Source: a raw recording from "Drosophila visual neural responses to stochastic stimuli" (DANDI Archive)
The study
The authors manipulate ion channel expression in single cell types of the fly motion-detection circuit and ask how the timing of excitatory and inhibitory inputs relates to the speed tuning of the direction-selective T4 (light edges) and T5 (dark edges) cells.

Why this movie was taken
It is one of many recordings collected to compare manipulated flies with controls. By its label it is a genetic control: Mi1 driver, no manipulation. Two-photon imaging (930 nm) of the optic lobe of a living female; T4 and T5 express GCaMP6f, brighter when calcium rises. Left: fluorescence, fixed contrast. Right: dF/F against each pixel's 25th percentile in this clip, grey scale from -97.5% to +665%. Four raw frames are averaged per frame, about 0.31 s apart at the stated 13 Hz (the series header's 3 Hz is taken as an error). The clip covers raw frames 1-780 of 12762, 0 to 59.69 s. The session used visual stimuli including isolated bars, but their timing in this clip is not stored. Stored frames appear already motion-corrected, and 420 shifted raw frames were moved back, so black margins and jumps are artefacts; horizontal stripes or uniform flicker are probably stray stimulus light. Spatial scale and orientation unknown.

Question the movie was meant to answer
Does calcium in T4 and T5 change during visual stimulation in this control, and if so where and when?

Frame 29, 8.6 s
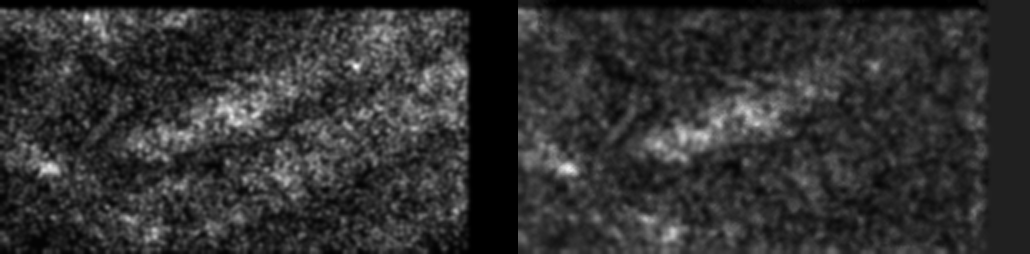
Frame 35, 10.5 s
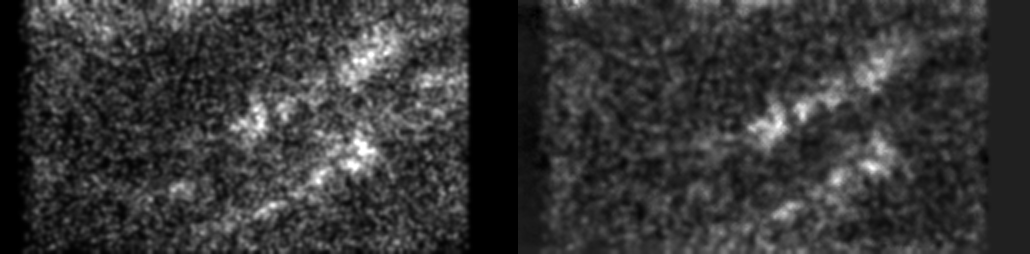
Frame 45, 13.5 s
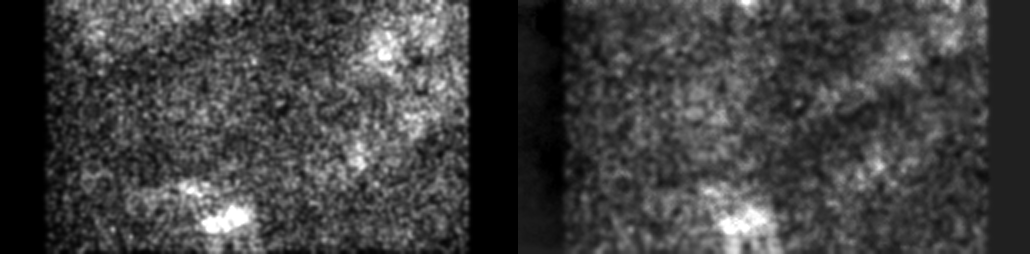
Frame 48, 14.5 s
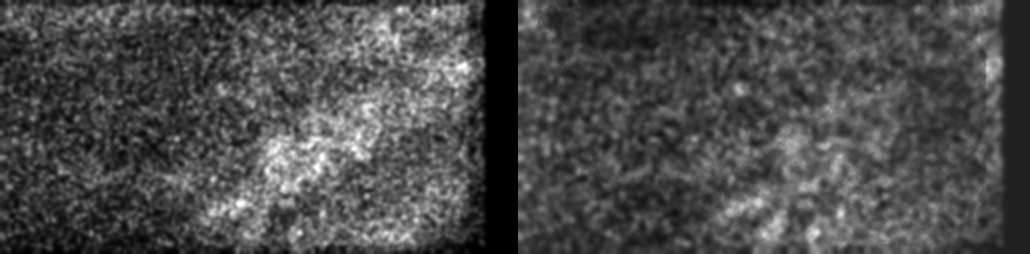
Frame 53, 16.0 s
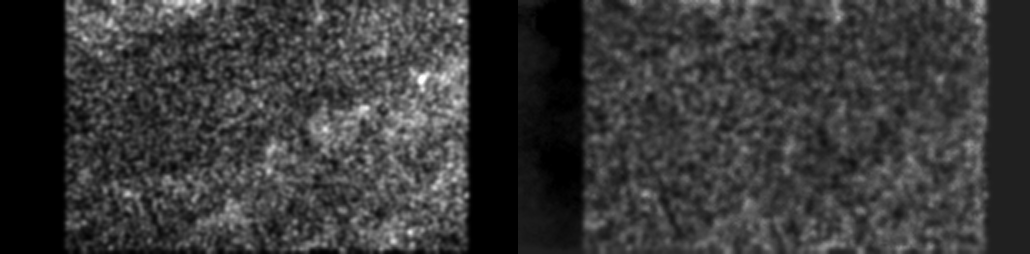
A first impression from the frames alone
Response onsets fall near a 12 s grid, with downward sweeps early in a slot and the band's upward sweeps about 4 s late. Seen: inner-strip or upper-band onsets occur near 8.0, 32.9, 44.9 and 57.2 s, close to multiples of about 12.3 s. The band's upward sweeps begin near 12.6 and 24.6 s, each about 4 to 4.5 s after a grid point (8 and about 20.3 s). The downward sweeps begin at the grid points near 33 and 45 s. The glow rises in the slots starting near 8, 33 and 57 s and falls in those starting near 20 and 45 s. Inference: the sequence is a light edge then a dark edge in one direction, followed by the same pair in the opposite direction. Receptive fields near one side of the screen would be reached late in one direction and early in the other. This would explain the reversal, the unequal delays and the glow with one schedule. The inner-strip response at 8 s, before the band sweep of the same slot, is not explained by a single edge.

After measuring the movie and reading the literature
Fly motion responses follow a hidden edge-stimulus timetable
In four of the five flies where it could be measured, the same tissue in fly motion-detecting cells responds at a repeating 12.3-second interval, late in two stimulus slots and early in the next two, as expected if edges swept the screen one way and then back.

What could not be tested comes first. There is no stimulus log, no stimulus-free recording, and only 60 s of each session. Edge polarity and direction are therefore inferred.

T4 and T5 cells report moving light and dark edges, and each axon terminal responds when an edge crosses its patch of visual space. A calcium sweep through the tissue should trace an edge crossing the screen. The first reader proposed a hidden timetable: a light then a dark edge one way, then the pair in reverse.

Much of this holds in the main movie. Glow in dark tissue rises at 8.0, 32.6 and 57.2 s and falls in between. Band activity runs up and right in slots 1 and 2 and down and left in slots 3 and 4, with median latencies of 5.2, 5.2, 1.2 and 1.9 s. The equal 12.3 s half-slot is not confirmed here: the same blocks respond 11.1-11.4 s apart in slots 1-2 and 12.6 s in slots 3-4.

Other flies settle the slot. In 4 of 5 other movies the same blocks respond at a median 12.31 s interval in both pairs, even when the partner response may fall anywhere 6-18.5 s away; 65-100% of blocks lie near that value against 10% by chance, and the slots 2-3 control gives 8.9-10.8 s. The fifth, rec_15982947, shows only the glow cycle.

The order of positions is kept within a pair in 10 of 10 comparisons. Between pairs it is reversed in 16 of 20: slots 1-4 in 5 of 5, but the two dark slots in only 2 of 4, with rho of about +0.5 in two flies. A map-shifting null is beaten in only 8 of the 22 comparisons that yielded a p, because neighbouring blocks are correlated. I therefore hold a shared timetable at about 90% and the full opposite-direction account at about 72%.

The single-edge account is also incomplete. In slot 1 the inner strip responds at 8.3-11.5 s, before the band sweep, beside an abrupt glow step; early activity of varying size appears in all five other flies.

Frame averaging limits timing to 0.31 s but cannot create ordered sweeps. Registration shifts may distort the main movie, yet three testable movies without noted re-shifting show the same timetable.

Biologically this is ordinary: sweeping edges are a standard probe for identifying T4 and T5 terminals (PMC8769539; PMC13211874). The source paper could not be opened. The gain is practical, recovering missing stimulus timing for these six control recordings; it shows no new property of the neurons.

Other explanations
1. Full-field flashes at slot starts (<5%). For: whole-field glow, abrupt step at 8 s. Against: ordered sweeps, latencies up to 5 s, order reversing between pairs in 16 of 20 comparisons.
2. Randomly timed or isolated bars (<5%). For: the session label. Against: 12.31 s in 4 of 4 flies, and glow that stays changed for about 10 s after a sweep.
3. Brain motion, registration or processing artefact (<3%). For: large shifts in this movie and rec_15982328, some during sweeps. Against: same timetable in three other testable movies with no re-shifted frames noted. Motion may explain the 11.1-11.4 s interval (untested).
4. Spontaneous waves (<2%). Against: time-locked between flies.
5. Slot 1 has two components, e.g. a luminance step or second edge at 8 s and the sweep at 12 s (about 50%; compatible with the main explanation). For: two-step glow in main, early inner-strip response, rises at 8-11 s of 0.22-1.33 times baseline in 5 of 5 other flies, though slow drift contributes in rec_15982947. Another direction layer meeting the edge elsewhere fits too.
6. The pairs move on different axes, or only the light pair is opposite (about 20%). For: positive slots 2-4 rho in 2 of 4 flies. Against: slots 1-4 negative in 5 of 5 and as strong as -0.90.

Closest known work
PMC8769539 (opened in passages; nearest): T4/T5 axon terminals with GCaMP6f, full-contrast ON and OFF edges crossing the whole screen at 20 deg/s in four or eight directions, the four-direction set used merely to identify T4 and T5 terminals. Same: cells, indicator, edge probe. Differs: pseudo-random order, different rig. Left as new: only the recovered timetable for these files.
PMC13211874 (opened in passages): same kind of edge probe for automated T4/T5 selection, pseudo-random order.
PMC5047565 (opened in passages): lobula plate layer responses to cardinal and diagonal gratings; not sweep timing.
PMC8371135 (opened in passages): receptive fields of T5 and its inputs, noise and flashes.
PMC5582866 (search hit, not opened): directional tuning of T4/T5 subtypes.
No retrieved paper reports recovering a schedule from glow; the search was limited.

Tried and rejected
Pattern similarity of odd slots: uninformative (1-5 r=0.49, 3-5 r=0.55, 1-3 r=0.44 in main). Whole-slot latencies were blurred by the early slot 1 response (slots 1-3 rho 0.02 in main). Narrow windows could bias the interval, so it was repeated with free partner windows. Map-shifting null mostly not significant for reversed pairs. Dark-pixel glow in rec_15982328 unusable. Step fits find ramp centres, not onsets.
Processing check: 4-frame averaging quantises time to 0.31 s, so 12.31 s (40 frames) means about 12.2-12.5 s, and absolute seconds depend on the stated 13 Hz; equal intervals do not. Averaging cannot create ordered sweeps. dF/F display was not used for intervals. The 60 s excerpt holds one of each slot, so repetition within a recording, and the proposed 12762-frame test, could not be checked. Registration shifts could displace blocks in main and rec_15982328.

